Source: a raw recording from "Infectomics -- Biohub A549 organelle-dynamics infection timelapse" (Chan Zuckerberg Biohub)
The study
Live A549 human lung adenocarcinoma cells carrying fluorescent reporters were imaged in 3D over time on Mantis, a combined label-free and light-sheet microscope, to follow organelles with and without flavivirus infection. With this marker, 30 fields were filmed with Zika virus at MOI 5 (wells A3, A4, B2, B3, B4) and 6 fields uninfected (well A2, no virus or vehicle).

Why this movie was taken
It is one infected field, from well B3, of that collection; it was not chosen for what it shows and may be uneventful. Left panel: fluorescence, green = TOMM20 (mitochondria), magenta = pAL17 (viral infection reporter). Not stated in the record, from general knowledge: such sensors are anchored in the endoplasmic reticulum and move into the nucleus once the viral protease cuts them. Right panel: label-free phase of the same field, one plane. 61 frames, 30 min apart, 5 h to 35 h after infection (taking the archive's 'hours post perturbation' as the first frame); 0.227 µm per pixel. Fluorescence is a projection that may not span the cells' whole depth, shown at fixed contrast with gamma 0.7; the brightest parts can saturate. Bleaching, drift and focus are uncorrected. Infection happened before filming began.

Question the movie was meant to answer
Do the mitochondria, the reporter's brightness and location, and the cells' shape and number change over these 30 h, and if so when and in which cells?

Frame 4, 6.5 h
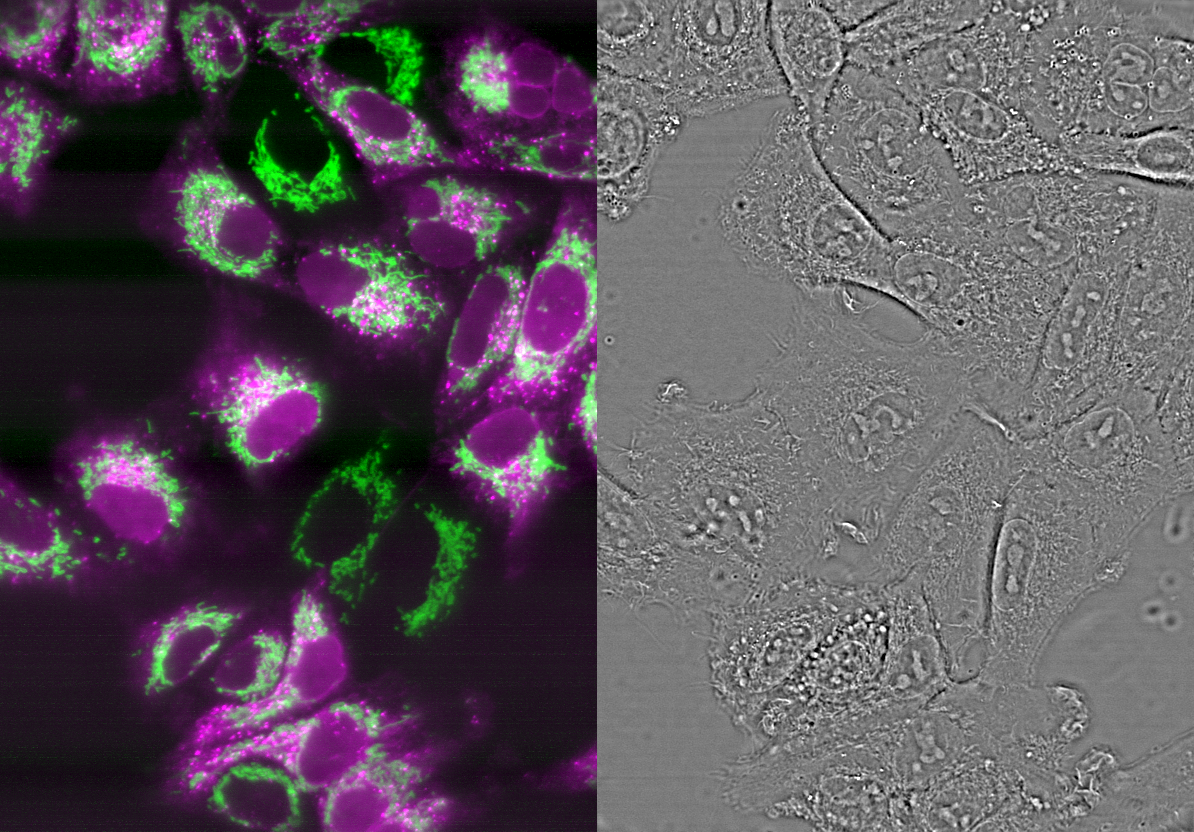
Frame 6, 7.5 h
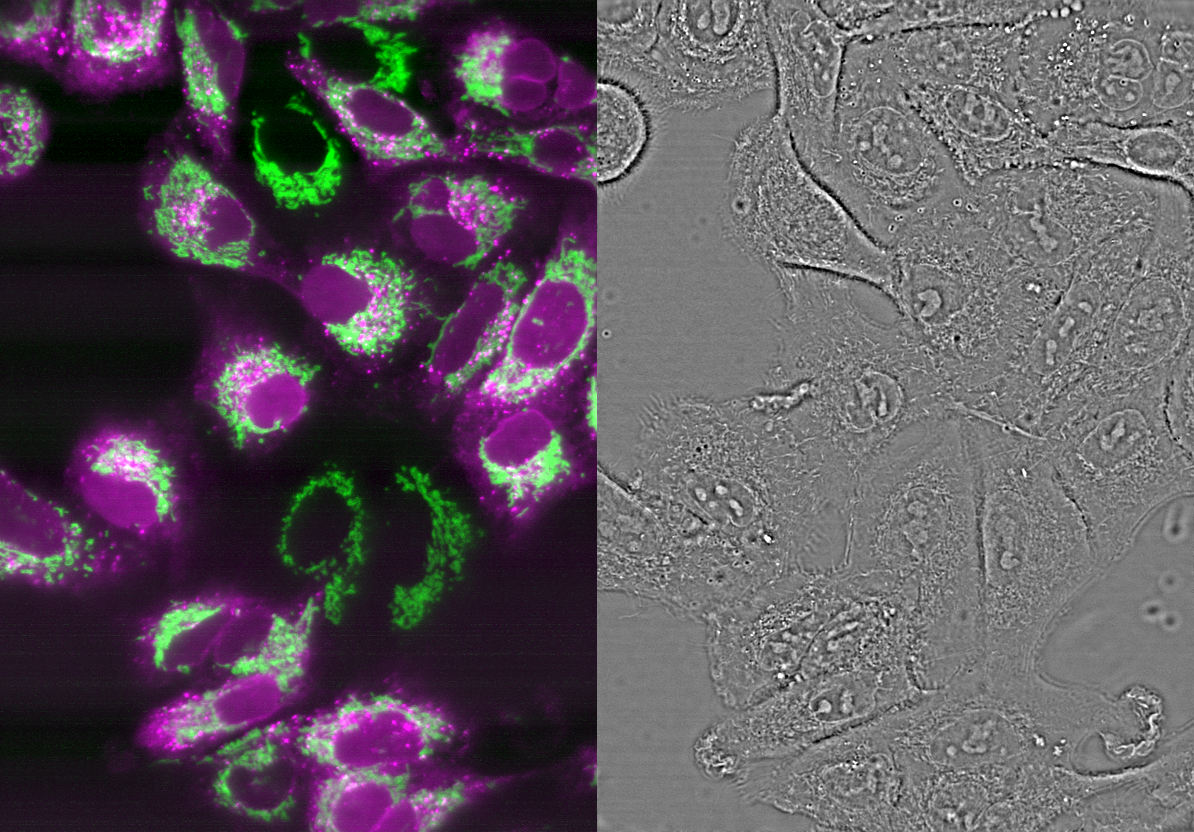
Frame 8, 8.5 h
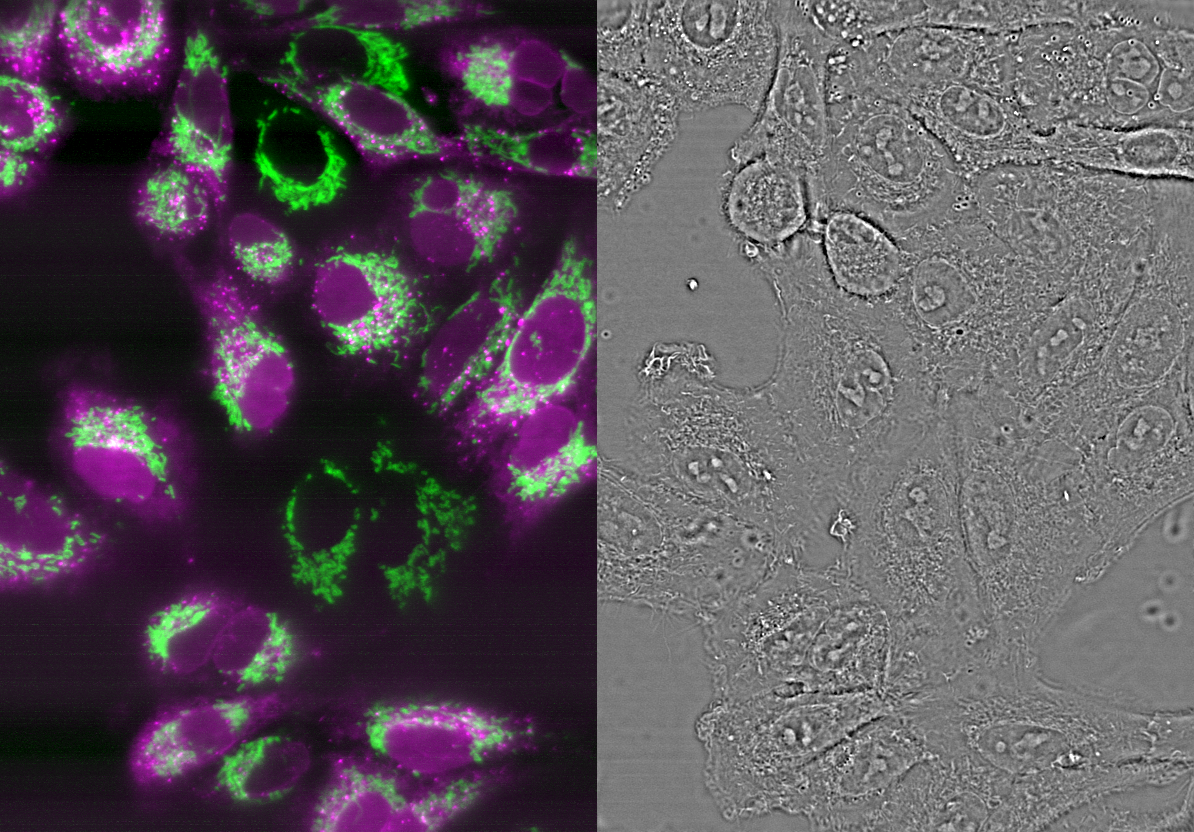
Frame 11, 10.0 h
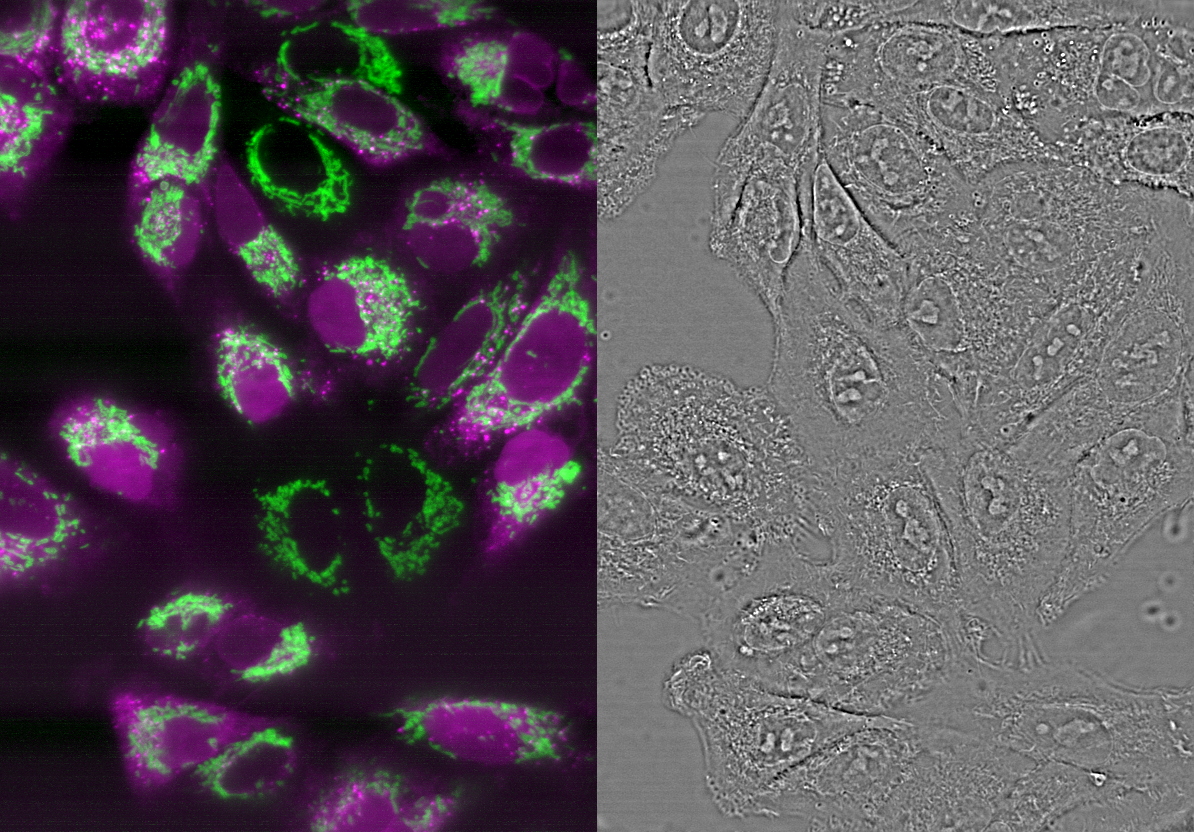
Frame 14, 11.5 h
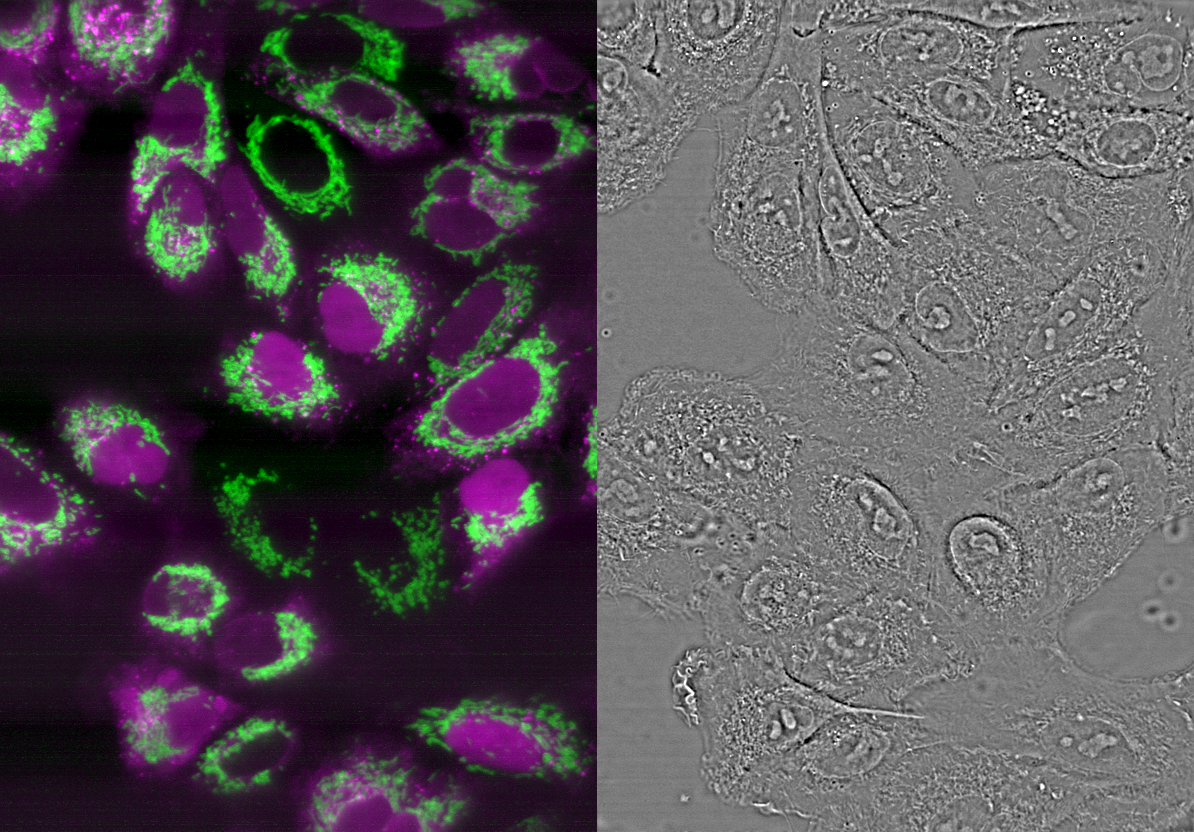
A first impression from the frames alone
Sister cells take opposite fates: one divides again, the other gains nuclear pAL17, caps its mitochondria at one pole and does not divide. Frames: both sisters start alike, with dim nuclei and a TOMM20 crescent. The left sister keeps a dim nucleus and perinuclear mitochondria and becomes two cells by 29.0 h, about 22 h after birth. In the right sister, TOMM20 pulls off the nucleus into a granular cap at one pole between about 20 and 25.5 h. Over the same period its nucleus goes from dim to clearly pAL17-filled, although nuclei generally fade, and it is still undivided at 35 h. Knowledge: sisters inherit similar reporter expression and cycle phase, so they control for the uneven expression that blocks attribution elsewhere. Inference: the right sister may have become productively infected late, or restrained the virus for longer. The cap differs from the mitochondrial ring seen in other reporter-positive cells.

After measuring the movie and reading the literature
Sister cells split: one reporter-positive, one divides
Two lung cells born from one division in a Zika-exposed culture went different ways: one filled its nucleus with the infection sensor at about 24 hours and bunched its mitochondria at one end, while its sister stayed sensor-negative and divided again; 3 of the 14 sister pairs followed disagreed in this sensor.

Missing first: I did not track uninfected sister pairs, so the test that would refute the finding was not done; there is no viral stain; and nuclear volume before 24.5 h was not measurable. What follows is one closely measured pair plus a small survey.

In this Zika-exposed A549 field two sisters are separate at 6.0 h and begin alike, with matching nuclear pAL17 (146 and 157) and mitochondrial crescents. They then diverge. The right sister's reporter marks a nuclear rim until about 23.5 h. Its nuclear interior climbs from 32 at 20 h to 103 at 27 h after background removal (twofold without) while the field dims. The nucleus-to-cytoplasm ratio goes from 0.37 to 1.68 by 24.5 h, dips to about 0.9-1.2, then reaches 2-3. Its mitochondria gather at one pole, the centroid moving from 8.4 to 12.6 µm away, and it does not divide. The left sister stays below about 0.53, is one-sided only transiently (21.5 h), and divides at 29.0 h into unfilled daughters.

Nuclear filling is the expected response of such sensors to viral protease. It increases during filming in all 4 infected movies opened and is rare in 2 uninfected ones, though one of these shows up to 3 unexplained flagged nuclei. In published A549 reporters translocation starts at 8-9.5 h (PMC5850402), so this cell is late. Late entry and slow replication cannot be told apart.

Sisters usually agree. Of 14 pairs followed in infected movies, 11 agree and 3 do not. The other discordant pairs are one in B2, judged by eye, and one in B4, 0.54 against 2.0 in a single frame. One B4 pair counted as agreeing still differs twofold in nuclear signal. Five pairs were measured; the rest are visual, some in crowded areas or not followed to the end.

The cap and the failure to divide are weaker. One-sided mitochondria occur in uninfected and unfilled cells, and 29 h without division may be ordinary. The pocket between nucleus and cap resembles Zika's perinuclear ER compartments (PMC10754076), without proof.

Could the data processing produce it? A projection of limited depth could mimic a nuclear rise if the nucleus moved in depth or overlying cytoplasm changed. It would not easily replace a rim with an even fill for 10 h. Fixed contrast and gamma were undone; the nuclear values are far from saturation. Thirty-minute sampling limits event times to about half an hour.

Reporter translocation and its cell-to-cell timing are known. What remains new is a within-lineage example: common parentage and a similar starting signal did not fix the reporter outcome in this pair.

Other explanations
1. Shrinkage, focus or withdrawal of overlying mitochondria raising the nuclear signal: about 0.1. For: area before frame 40 unmeasured, projection, cap leaves at the same time. Against: mitochondria-free pixels, rim contrast lost, filled for 10 h.
2. Reporter leak or envelope damage without infection: about 0.07. For: no stain, a few flagged nuclei in other7. Against: rare in uninfected fields, smooth nucleus with nucleoli in phase.
3. Mistracking: under 0.03; nearly every frame from 30 to 61 viewed.
Separate questions, not competing with the above:
4. Cap and non-division are ordinary sister variability coinciding with infection: about 0.4. One-sided mitochondria occur in uninfected cells, in unfilled cells of infected wells and transiently in the left sister.
5. Unequal sharing of virus at the 6 h mitosis: about 0.1, not testable here.
6. Effect of the vacuolated neighbour beside the pair: about 0.05.

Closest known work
Nearest: PMC5850402 (opened at passages): ZIKV protease reporter with NLS-GFP in A549, live. Nuclear translocation in single cells from 8-9.5 h, none in mock. Same virus, cell line and type of readout. What is left as new: comparison of sisters, and the simultaneous mitochondrial cap; neither was in the passages read.
PMC9640912 (opened at passages): ER-anchored reporter in DENV-infected U2OS moves to the nucleus with per-cell timing, none in mock. No sister comparison in passages read.
PMC10754076 (opened at passages): ZIKV concentrates ER in perinuclear compartments in live cells; possible reading of the pocket. No sister fates in passages read.
PMC9708068 (abstract only): uninfected intestinal organoid sisters behave alike in proliferation.
PMC12322191 (abstract only): unequal mitochondria and sister fate in C. elegans, not infection.
The searches did not return sister discordance in flavivirus infection; they were few and match only titles and abstracts.

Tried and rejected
Nuclear area and integrated signal before frame 40: segmentation leaked, not used. First population script crashed before its counts; its right-sister values are valid, and the counts come from a rerun with a relative mitochondrial threshold. Right-sister polarity failed at 33 h. Rejected: that this pair is unique (B2 and B4 pairs also disagree); that sisters usually disagree (11 of 14 agree); that a polar cap marks infection (caps and crescents occur in unfilled and uninfected cells). Not run: uninfected sister pairs, uninfected cycle lengths, division rate of filled cells.

